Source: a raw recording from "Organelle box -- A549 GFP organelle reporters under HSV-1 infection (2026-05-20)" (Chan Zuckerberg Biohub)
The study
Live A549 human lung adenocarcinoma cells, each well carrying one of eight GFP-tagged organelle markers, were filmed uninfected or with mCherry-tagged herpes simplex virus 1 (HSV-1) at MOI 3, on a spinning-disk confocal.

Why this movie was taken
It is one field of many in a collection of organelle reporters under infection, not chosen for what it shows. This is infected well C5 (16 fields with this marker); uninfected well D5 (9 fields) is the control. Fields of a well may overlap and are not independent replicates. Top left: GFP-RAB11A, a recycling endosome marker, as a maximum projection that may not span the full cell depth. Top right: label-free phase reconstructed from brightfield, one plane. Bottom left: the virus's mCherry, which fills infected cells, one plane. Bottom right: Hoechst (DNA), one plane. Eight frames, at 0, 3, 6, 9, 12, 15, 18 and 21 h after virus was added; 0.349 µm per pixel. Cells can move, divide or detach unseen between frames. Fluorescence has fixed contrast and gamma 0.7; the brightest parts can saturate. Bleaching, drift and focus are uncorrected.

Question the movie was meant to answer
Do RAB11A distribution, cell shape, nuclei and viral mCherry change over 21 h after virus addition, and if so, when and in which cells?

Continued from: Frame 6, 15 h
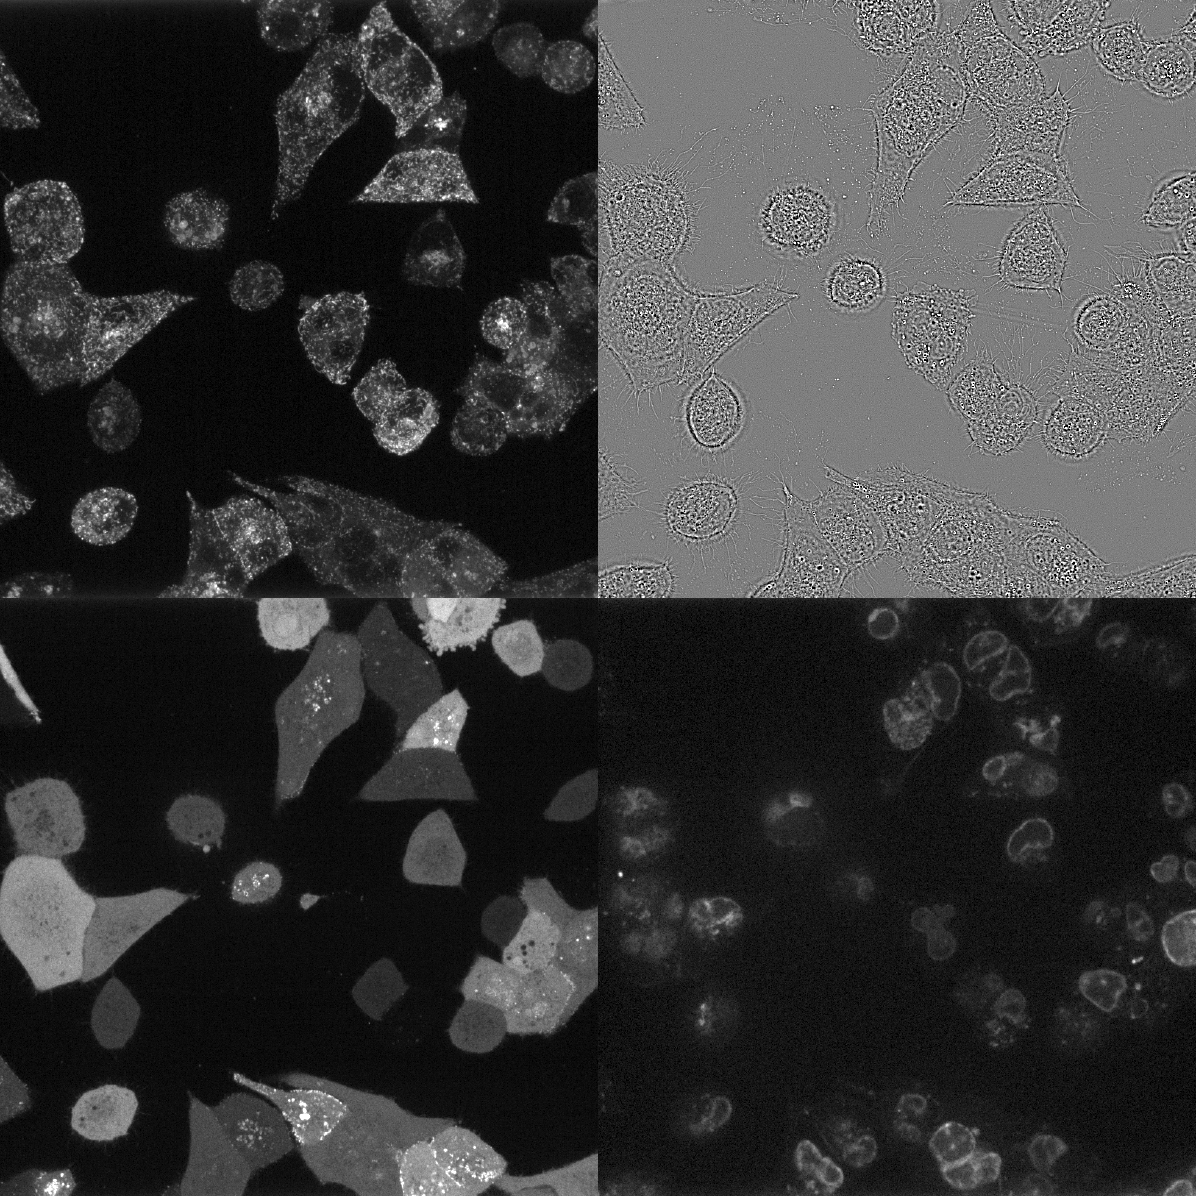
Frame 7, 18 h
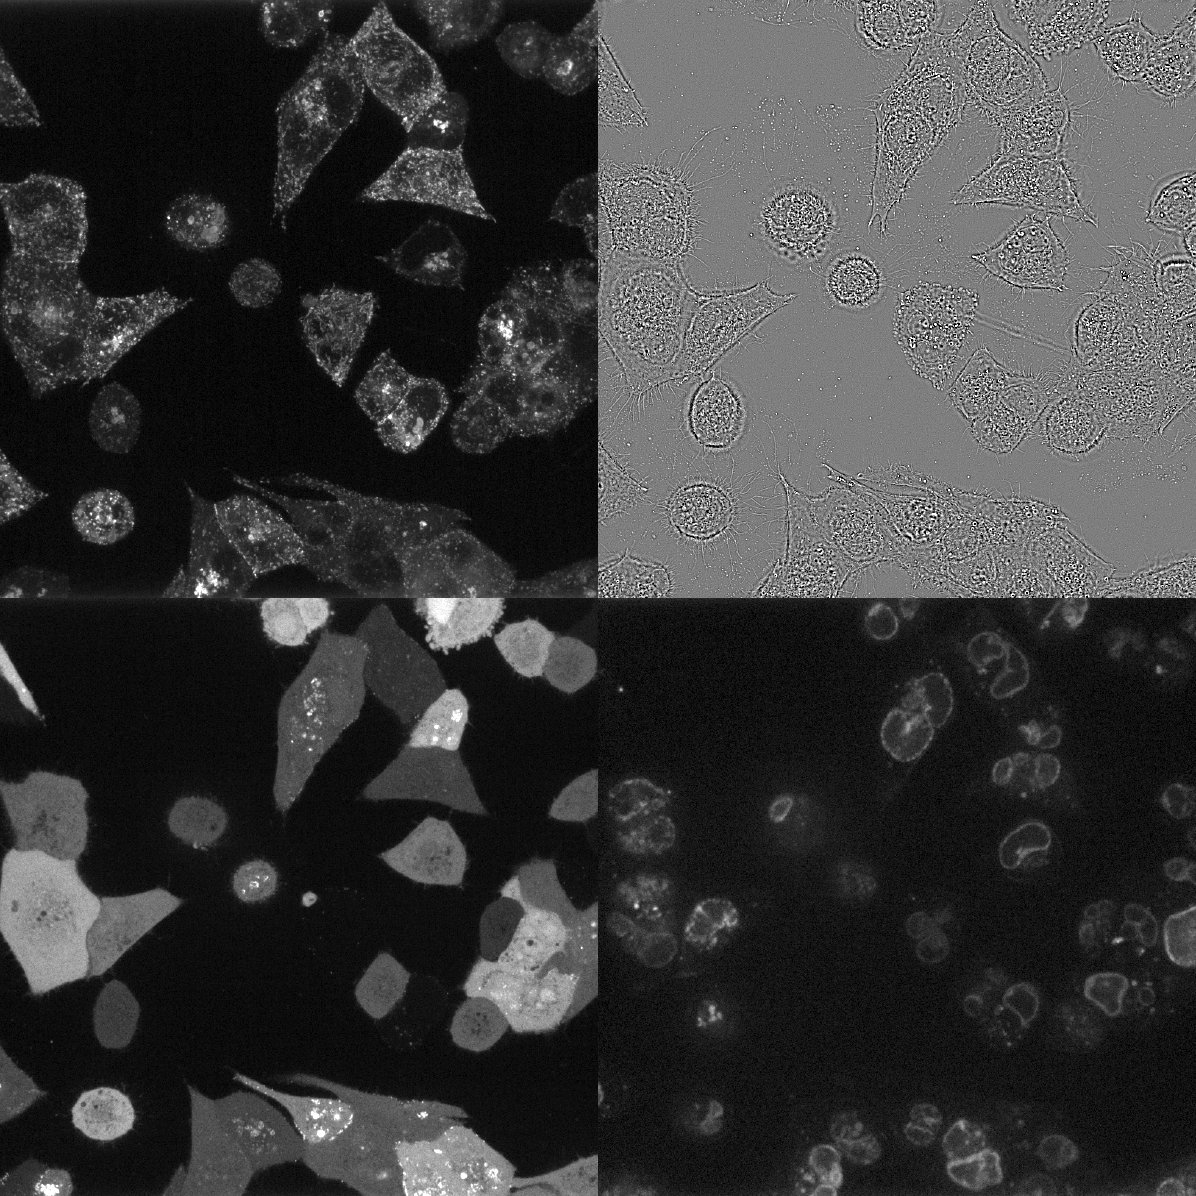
Infection now looks more like a slow, sustained state than a collapse: late-reporting A549 cells accumulate more mCherry, and several cells have rebuilt adhesions. The disc near the top right and the reporting lobe of the lower central pair have brightened. The pair's other lobe now shows a very faint mCherry fill out to its own edge, along with specks, so it has probably just begun to report; the neighbouring central cell is still at background.

The upper left-group cell, which had contracted at 15 h, has regained about half of the area it lost; the teardrop cell has extended a point, and the lower pair is more angular. Rounding is therefore recoverable even in cells that have expressed viral protein for hours.

GFP-RAB11A clustering strengthens in the right-hand group, the lower-left part of the lower group and the top-right disc. The right-hand cluster lies in a weakly reporting cell, so clustering does not scale with mCherry. RAB11A also lines the lower pair's contact, perhaps recycling membrane to it or simply overlapping edges.

The tapered cell's nuclei are more sharply rimmed, consistent with chromatin displacement. The faint lobe's nucleus, nearly even at 12 h, is now rimmed as well, so in this cell the rim appears with the first trace of viral expression rather than in a silent cell.

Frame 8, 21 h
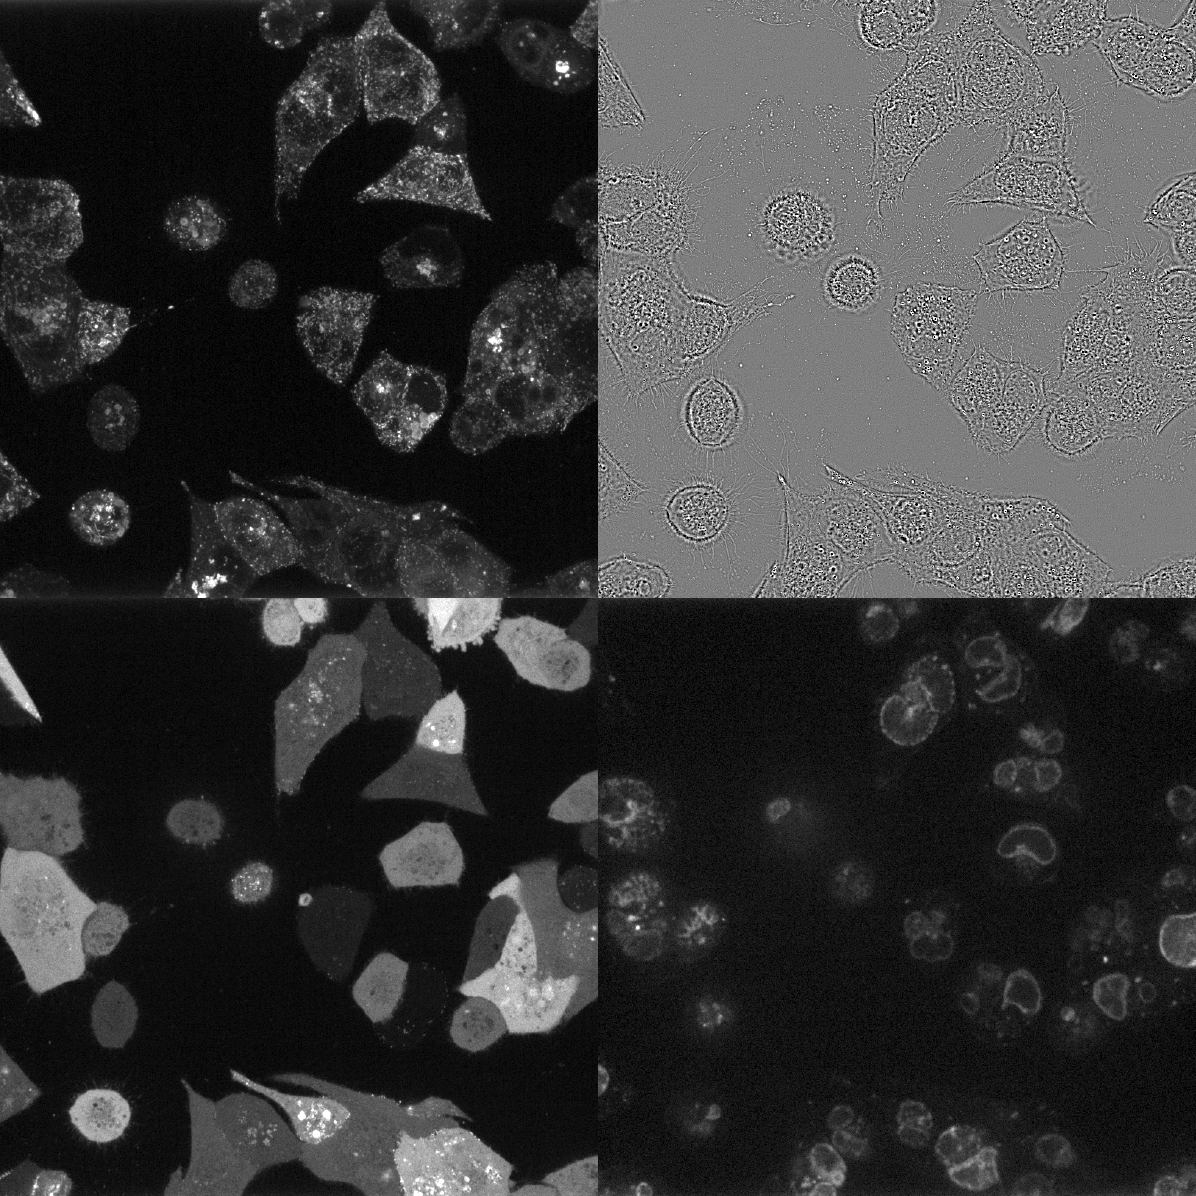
Viral expression is still recruiting cells at 21 h: the long-silent central A549 cell now fills faintly with mCherry. A slow start from the original inoculum or spread from neighbours could explain this. The lower pair's other lobe is fainter still but now clearly above background, with specks as well.

The pointed cell of the left group has pulled in its process and rounded, leaving fibres where adhesions held, while the teardrop cell has broadened. Adhesion thus still fails and recovers cell by cell. At the top right, one reporter has spread around or beneath its neighbour; their mCherry levels stay distinct, arguing against fusion.

RAB11A stays clustered there and in the right-hand group. In the teardrop cell it sits in the nuclear indentation, a typical centrosomal position. The faint lobe is also clustered, so clustering does not need strong viral expression. mCherry foci in the tapered cell and a small disc are finer and more scattered, so those aggregates are probably dynamic.

Uninfected cells make the contrast plain: at the same age they form a nearly closed, spread sheet with evenly stained nuclei and few large RAB11A clusters. Retraction, rimmed nuclei and clustering therefore accompany infection here, even though none follows mCherry level cell by cell.

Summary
A549 cells hold a flat sheet through adhesions and recycle membrane through RAB11A endosomes. HSV-1 uses the nucleus for gene expression and genome replication, and cytoplasmic membranes, including Rab11-dependent recycling endosomes in other cells [PMC8262985], for final wrapping. At 0 h the sheet was spread and mCherry-silent, with RAB11A in fine puncta and some clusters beside nuclei. By 3 h cells had retracted widely while mCherry was only just detectable; by 9 h they covered half their starting area. Viral expression spread unevenly: about an eighth of the cell area was clearly positive at 6 h, half at 9 h, three quarters at 12 h and nine tenths at 21 h. Nuclear rims appeared with reporting, from 3 h in the first reporter and 6 h in the tapered cell, consistent with replication compartments displacing chromatin. RAB11A was scattered in many cells at 6–9 h, then formed dense clusters, often beside the nucleus, by 15–21 h. Two pairs of neighbours probably fused, by 9 h and 12 h. Some cells rounded late and others re-spread, and most reporters persisted without mass lysis.

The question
Yes for all four, with different confidence. Viral mCherry starts at about 3 h and spreads cell by cell through 21 h. Cell shape changes first, by 3–6 h, even in cells without mCherry: covered area fell from 76% to 44% by 6 h and 36% at 21 h. Three uninfected fields instead grew from 49–67% to 82–95%, and two more fields of the infected well also shrank. Nuclei become rimmed mainly in reporting cells, which uninfected nuclei rarely show; dimming is steeper than in the control by 6 h, but focus contributes. Large RAB11A clusters took up about six times more of the cell area at 21 h than at 0 h, a rise shared by the other infected fields, while in controls they declined. Rounded, thicker cells project differently, and clustering does not follow mCherry level. With one infected and one control well, a handling difference is not fully excluded.

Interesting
1. The teardrop cell's nucleus goes from oval and even at 6 h to rimmed at 9–12 h, just as it starts reporting, and deeply indented at 21 h, with RAB11A gathering in the hollow from 15 h. A centrosomal or viral assembly compartment may be pressing on it. The order and co-location are clear, the cause a guess. Stain pericentrin, viral glycoproteins and capsids, and depolymerise microtubules.

2. Between 9 and 12 h the tapered reporter and a RAB11A-bright, nearly silent cell lose their border, even out both fluorescent signals and share one outline with two nuclei. Fusion is likely, though rare in HSV-1 infection [PMC5962101], and could carry infection directly into a neighbour; overlap in a 3 h gap is the alternative. Mark the plasma membrane and image every few minutes.

3. Neighbours differ greatly in onset: in the lower central pair, one lobe reports from 15 h while its partner shows only a very faint fill at 18–21 h. Dose, cell state or repression of viral genomes could explain it; the delay is solid, the cause unknown. Detect viral genomes by FISH and ICP4 by staining, and follow the pair longer.

